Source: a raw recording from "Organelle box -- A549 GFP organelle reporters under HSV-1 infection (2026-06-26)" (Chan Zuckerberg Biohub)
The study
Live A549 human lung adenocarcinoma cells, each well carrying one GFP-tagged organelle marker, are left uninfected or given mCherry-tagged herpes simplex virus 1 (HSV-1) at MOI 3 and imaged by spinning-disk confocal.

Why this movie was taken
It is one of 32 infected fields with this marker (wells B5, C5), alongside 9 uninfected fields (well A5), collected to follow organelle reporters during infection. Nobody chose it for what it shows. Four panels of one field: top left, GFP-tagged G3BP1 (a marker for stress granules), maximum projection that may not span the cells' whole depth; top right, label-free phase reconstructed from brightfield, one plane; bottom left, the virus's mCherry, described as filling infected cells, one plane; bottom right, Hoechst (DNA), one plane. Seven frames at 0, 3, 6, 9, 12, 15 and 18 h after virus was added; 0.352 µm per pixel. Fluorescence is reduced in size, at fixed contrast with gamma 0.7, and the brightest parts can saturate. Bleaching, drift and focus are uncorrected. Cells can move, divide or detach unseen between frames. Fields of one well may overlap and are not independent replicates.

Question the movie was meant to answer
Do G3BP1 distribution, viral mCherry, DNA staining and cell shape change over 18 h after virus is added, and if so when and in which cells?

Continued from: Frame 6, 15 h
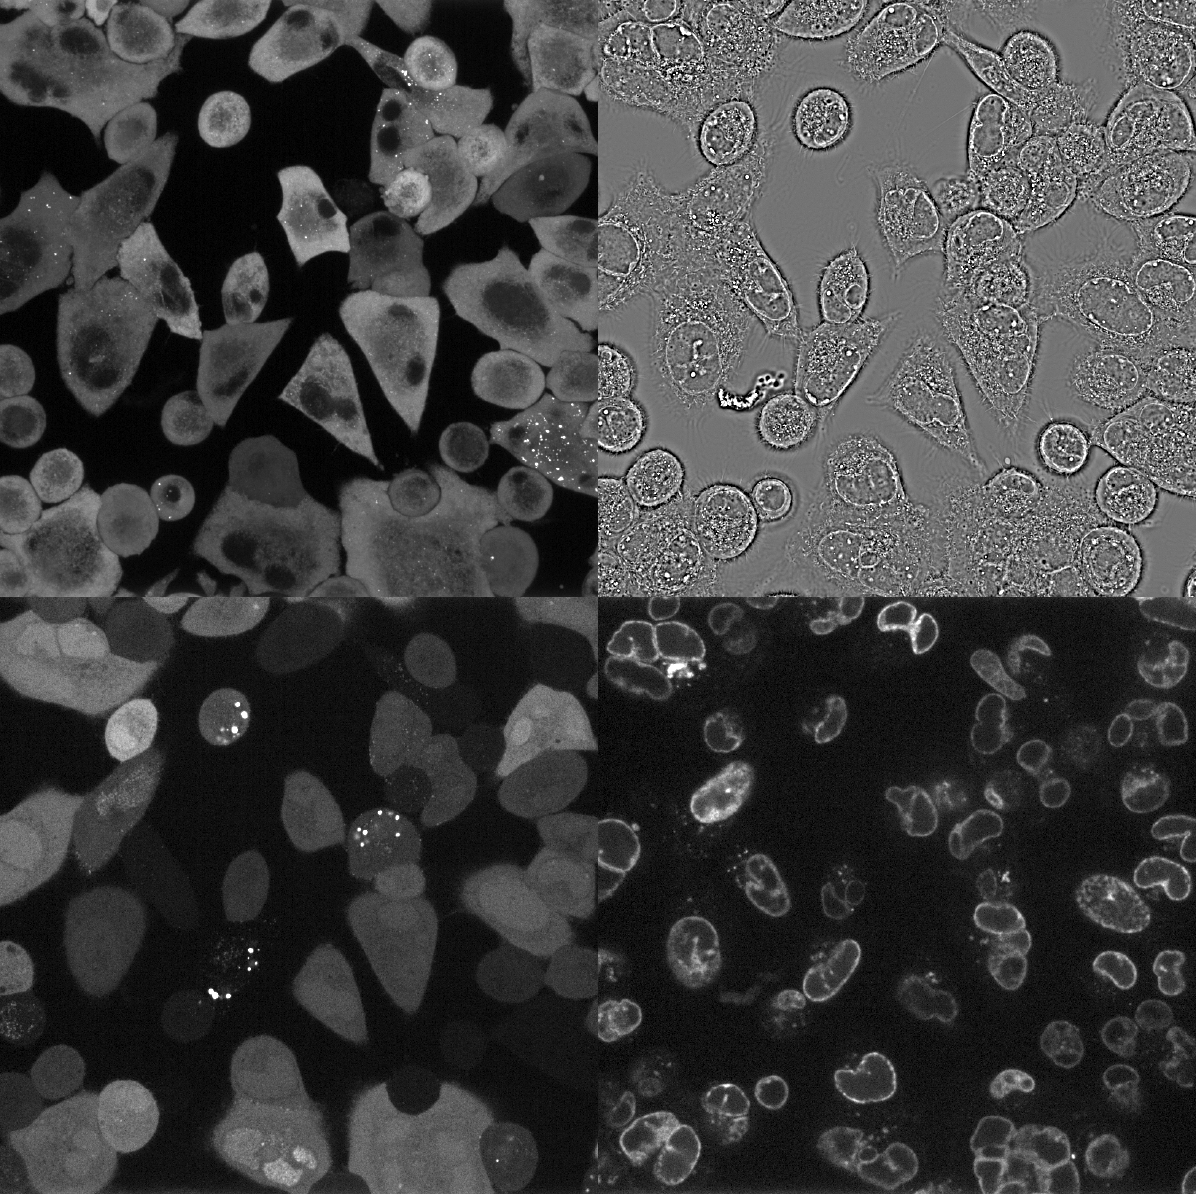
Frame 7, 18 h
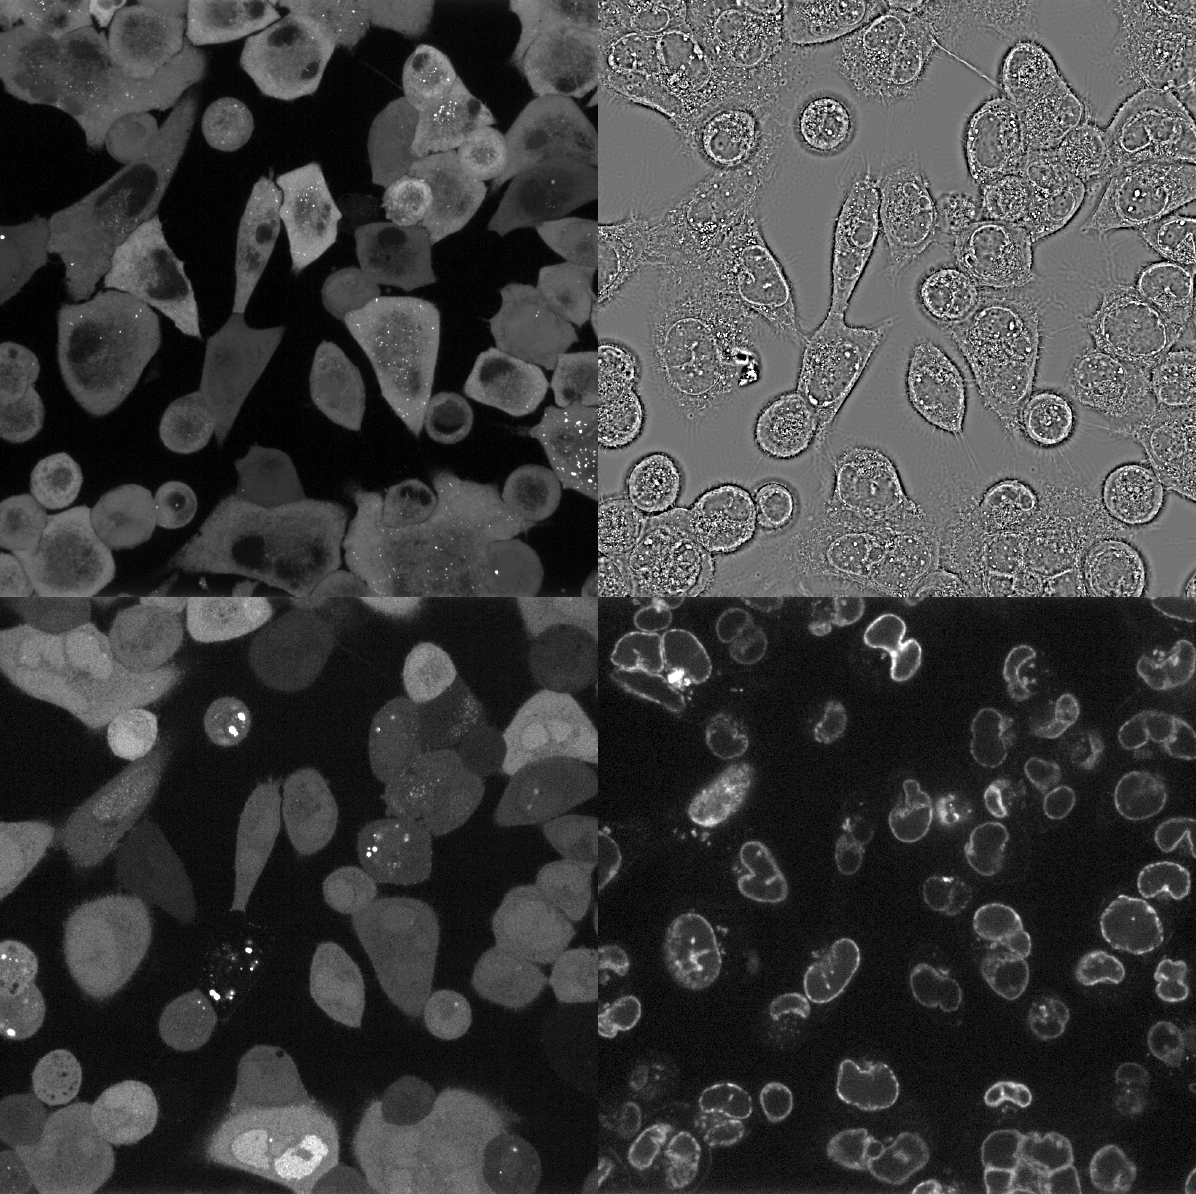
Late in infection, G3BP1 condensation now appears inside cells already expressing viral product. The kite-shaped cell right of centre and the large multinucleate cell at lower right, both mCherry-positive at 15 h, have gained many fine foci, and the compact cell above the middle keeps those it had. The earlier idea that strong viral expression keeps G3BP1 diffuse therefore holds poorly at this stage. Accumulating double-stranded RNA or waning viral suppression could stall translation again, but foci this small may be RNase L-dependent G3BP1 bodies, which A549 cells make readily (PMC7008361). Coarse granules persist in the nearly mCherry-negative cell at the lower-right edge. The narrow cell at left keeps only a few specks while its mCherry rises from very faint to moderate.

Cells have also lost diffuse G3BP1-GFP: median signal is about 40% below its 0 h level, against about 6-7% in two uninfected fields, so bleaching alone is an unlikely cause; host shutoff may contribute.

mCherry has risen sharply in two nuclei of the bottom-centre cell, possibly in replication compartments. Hoechst rims around dark interiors remain common.

Shape still changes both ways: the oval central cell has stretched toward neighbours, while the triangular cell beside it has contracted into a spindle. Most cells remain attached, without clear widespread lysis.

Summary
HSV-1 remodels these A549 cells asynchronously, and their G3BP1 response varies from cell to cell. G3BP1 disperses in translating cells and can condense with stalled mRNA into stress granules; in other work, HSV-1 opposes that block. At 0 h the sheet was nearly confluent and G3BP1 almost entirely diffuse. Cells had begun to draw apart at 3 h, and by 6 h many had retracted, rounded or blebbed, a minority held multiple G3BP1 foci, and mCherry was barely detectable. By 9 h more than a dozen cells expressed mCherry, mostly with diffuse G3BP1, and half the measured nuclei had Hoechst rims around dark interiors, consistent with chromatin displaced by viral replication compartments. mCherry strengthened and spread through 12-18 h, concentrating in some nuclei from 12 h. The large cell at left had foci at 6 and 9 h, lost most by 12 h and was clearly mCherry-positive at 15 h. By 18 h several mCherry-positive cells held fine foci, and G3BP1-GFP signal had fallen about 40%, against 6-7% in uninfected fields. Most cells stayed attached; some spread again.

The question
Largely answered for timing, less so for cause. All four features changed. G3BP1 foci increased in a minority by 6 h, at first mainly in cells without clear mCherry (6, 9 h), then also in mCherry-positive cells (15, 18 h). mCherry was marginal at 6 h, clear at 9 h and widespread by 12 h, covering about two thirds of cell area then and nine tenths at 18 h. Hoechst rims began by about 6 h (15% of measured nuclei) and were common from 9 h (50%, then 76% at 18 h), mainly but not only in mCherry-positive cells. Shape changed earliest, before clear mCherry. In two uninfected fields measured over the same 18 h, gaps closed instead of opening, G3BP1 foci stayed at one or a few near the nucleus, and no measured nucleus became rimmed. Retraction from 6 h, scattered foci and rims are therefore probably infection-related, though those fields came from one sparser well and the 3 h loosening varied between infected fields. For single cells the link stays open: lacking mCherry does not mean uninfected, and 3 h gaps prevent tracking many cells.

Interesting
1. Fine G3BP1 foci appear late in mCherry-positive cells, such as the kite-shaped cell (diffuse at 15 h, about 26 foci at 18 h). Viral control of translation arrest may wane, or these may be RNase L-dependent G3BP1 bodies, which A549 cells form in response to double-stranded RNA (PMC7008361). The change is clear, its identity uncertain. Test: stain for TIA1 and FMRP, which are enriched in stress granules but less so in RNase L bodies, and phospho-eIF2α, with PKR or RNase L knockout.

2. In the bottom-centre cell, nuclear mCherry grows from faint patches at 12 h to bright ones at 15 h and nearly fills two nuclei at 18 h, one brighter and with dark voids. The tagged product may concentrate in replication compartments that mature unequally despite a shared cytoplasm. Confidence is high for accumulation, moderate for inequality in one plane. Test: stain ICP8 and label new DNA with EdC, using z-stacks.

3. A cell just left of and below the centre carries mCherry puncta, distinct from 12 h and bright at 15 and 18 h, but almost no diffuse mCherry, while its G3BP1 stays diffuse. Its nucleus has the Hoechst rim and dark interior of expressing cells, so it may be infected yet hold the product in vesicles or aggregates; engulfed material from neighbours or autofluorescent lysosomes remain possible. The pattern is clear, the cause a guess. Test: LAMP1 staining, spectral imaging and ICP4 staining.

